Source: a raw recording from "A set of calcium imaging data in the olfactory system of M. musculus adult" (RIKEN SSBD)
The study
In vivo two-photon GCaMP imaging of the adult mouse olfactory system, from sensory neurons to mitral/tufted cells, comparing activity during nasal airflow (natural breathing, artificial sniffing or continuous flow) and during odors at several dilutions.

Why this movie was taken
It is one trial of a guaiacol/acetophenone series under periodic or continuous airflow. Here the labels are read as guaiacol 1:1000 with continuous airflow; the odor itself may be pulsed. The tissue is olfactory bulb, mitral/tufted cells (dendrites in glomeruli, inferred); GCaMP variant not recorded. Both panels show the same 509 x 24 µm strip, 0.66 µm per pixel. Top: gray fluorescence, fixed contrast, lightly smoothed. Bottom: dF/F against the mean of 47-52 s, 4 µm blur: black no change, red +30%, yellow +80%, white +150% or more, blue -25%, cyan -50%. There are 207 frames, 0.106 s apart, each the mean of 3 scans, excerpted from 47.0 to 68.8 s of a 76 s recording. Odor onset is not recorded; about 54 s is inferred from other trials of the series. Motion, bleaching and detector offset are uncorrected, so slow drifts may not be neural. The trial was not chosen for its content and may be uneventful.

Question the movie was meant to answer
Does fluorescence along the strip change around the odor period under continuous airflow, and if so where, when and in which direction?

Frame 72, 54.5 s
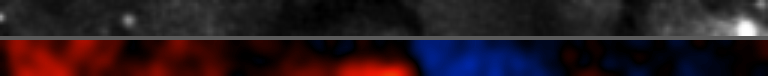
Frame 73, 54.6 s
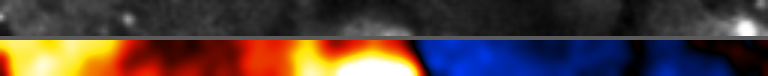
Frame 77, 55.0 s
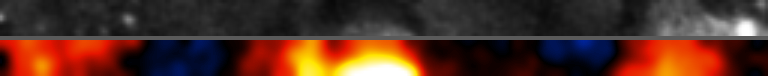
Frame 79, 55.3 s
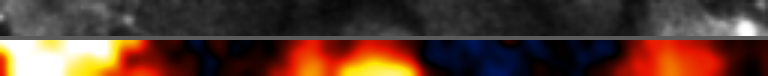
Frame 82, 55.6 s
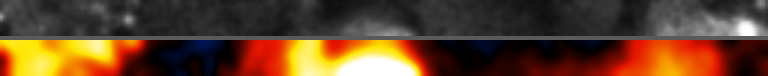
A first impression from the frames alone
Ten 0.6 s volleys during the odor under nominally continuous airflow, absent before and after. Seen: the far-end dendrites fire ten volleys 0.6 s apart from 54.6 to 60.1 s, swinging between about 30-45% and 130-140% or more. No such rhythm appears before 54.5 s or after 60.1 s. Background knowledge: steady airflow should remove sniff pacing, and 0.6 s is the artificial sniff period of the series. Inference: a pulsed odor line within steady carrier air, or a pressure pulse that only matters when odor is present, paces the bulb. Intrinsic bursting that locks several glomeruli at exactly this period is less likely. If the airflow was truly steady, the trial isolates odor-concentration pulsing from mechanical pulsing.

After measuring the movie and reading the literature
Smell cells beat with odor puffs in steady air
With air labeled as flowing steadily through a mouse's nose, cells in its smell center flashed ten times at 0.6-second intervals only while odor was on, in all three such recordings looked at; the odor was probably given in ten puffs, though the puffs themselves were not recorded.

When a mouse sniffs, odor and air pressure pulse together in its nose, and both can drive the olfactory bulb. In this trial the air is labeled continuous, yet the mitral/tufted dendrites beat. What cannot be tested comes first: no valve, odor or pressure trace exists, so pulsed odor delivery is an inference, and a weak pressure ripple during odor is not excluded in this movie.

The beat itself is seen. The far-end glomerulus gives ten peaks from 54.73 to 60.10 s, 0.596 ± 0.017 s apart, and the gap-edge glomeruli give ten as well. In this movie 0 of 9 regions show the rhythm above noise before or after odor and 9 of 9 during it. Motion, saturation and duplicate frames do not explain it. Frames give five to six samples per cycle, so averaging does not create it; absence before and after is known only within the excerpt.

It repeats in 3 of 3 continuous trials at the far end. The two guaiacol trials match at r = 0.99 after one common shift of 65-70 ms. Acetophenone keeps ten far-end volleys but not a clear gap-edge train. Both periodic trials show the rhythm outside odor in 9 of 9 regions, so the labels are credible. One region in one continuous trial (61) was slightly above noise before odor.

External pacing is therefore well supported (about 96%). Whether the pulses were of odor alone is less certain (about 80%). The best evidence is one glomerulus, at 365-400 µm, which follows clean periodic air at 0.31-0.32 and periodic acetophenone at 0.24-0.25, but stays within noise (0.022, floor maximum 0.027) in continuous acetophenone. That is one of three continuous trials. In the guaiacol trials the same place is modulated at 0.08-0.11, and in the acetophenone trial the right-end region is modulated at 0.055, above its floor of 0.017. I read these as inhibition or neuropil, untested.

This is best explained by experimental design. The files are named for Figure 8/S8, and the record says the odor may be pulsed. The presumed source, Iwata et al. 2017, was not available to read. The nearest opened paper shows mouse mitral/tufted cells following odor pulses with total airflow held nearly constant (PMC9145232); in rats, continuous clean air produced no slow rhythm (PMC3027679).

The first reader's observation holds, and external pacing holds. The choice between odor and pressure pulses leans to odor. Interest is low: what remains, a 121-132 ms lag between glomeruli in 2 of 2 guaiacol trials, is probably what the experiment was built to measure.

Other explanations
Pressure pulse from the odor valve, acting alone or together with odor puffs: about 16%. For: 9 of 9 regions modulated during guaiacol, the 365-400 µm glomerulus at 0.08-0.11; 435-475 µm modulated in trial 58. Against: the 365-400 µm glomerulus is within noise in trial 58, one glomerulus in one trial.
Label error (airflow periodic): under 1%. Against: 1 of 54 no-odor region-tests above floor in continuous trials against 36 of 36 in periodic trials.
Intrinsic bursting triggered by odor: about 2%. Against: same count and period across trials and odors, common shift, r = 0.99.
The animal's own breathing: about 1%. It would have to start with odor and keep the same period in three trials. Whether it breathed through the nose is not recorded.
Motion, detector or averaging artefact: under 1%. Common gain change is excluded by spatially different amplitudes and phases.

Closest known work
Nearest: PMC9145232 (opened by passages; Dasgupta et al. 2022): mouse mitral/tufted cells follow odor pulse trains (2 and 20 Hz for membrane potential) with total airflow held nearly constant by blank valves, and blank trials as control. Same: odor pulses pace mitral/tufted cells without flow pulses. Differs: electrophysiology, breathing animals, faster rates, and measured odor and flow. Left as new here: only dendritic calcium imaging at 0.6 s under artificial continuous flow, which is probably the source paper's own condition.
PMC3027679 (opened by passages): in rats with simulated nasal airflow, continuous deodorized air never induced a slow field-potential rhythm, while respiration-modulated air did. Same: no rhythm in steady clean air. Differs: rat, electrical recording; no pulsed odor in steady air in the passages read.
PMC8127944 (opened by passages): mitral/tufted glomerular activity follows odor plume dynamics. Differs: natural plumes.
PMC13116878 (opened): summarizes Iwata et al. 2017 on airflow responses in sensory axons and mitral dendrites.
PMC12506969 (opened by passages): credits Iwata et al. with sniff-induced, glomerulus-specific oscillation crucial for phase coding.

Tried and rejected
Motion, saturation and duplicate frames. Label error, bursting and breathing, from rhythm before, during and after odor in five movies. Pressure pulsing, using the 365-400 µm glomerulus as a flow sensor: disfavored in trial 58, not excluded in either guaiacol trial; my first draft rejected it too firmly. A 10 µm strip map finds the weak pre-odor signal of trial 61 in 7 adjacent strips from 290 to 360 µm (0.037-0.045), not in 62 or 58: an unexplained single-trial fluctuation. The right-end region is a poor comparison across trials, because its baseline falls from 95 to 35. Averaging and excerpt: 0.106 s frames give 5-6 samples per cycle, enough for 0.6 s. Aliasing of a rhythm near 8 or 11 Hz is arithmetically possible but implausible for calcium swings this large (inference). Fixed-period summaries cannot create a ten-peak train that is visible frame by frame.

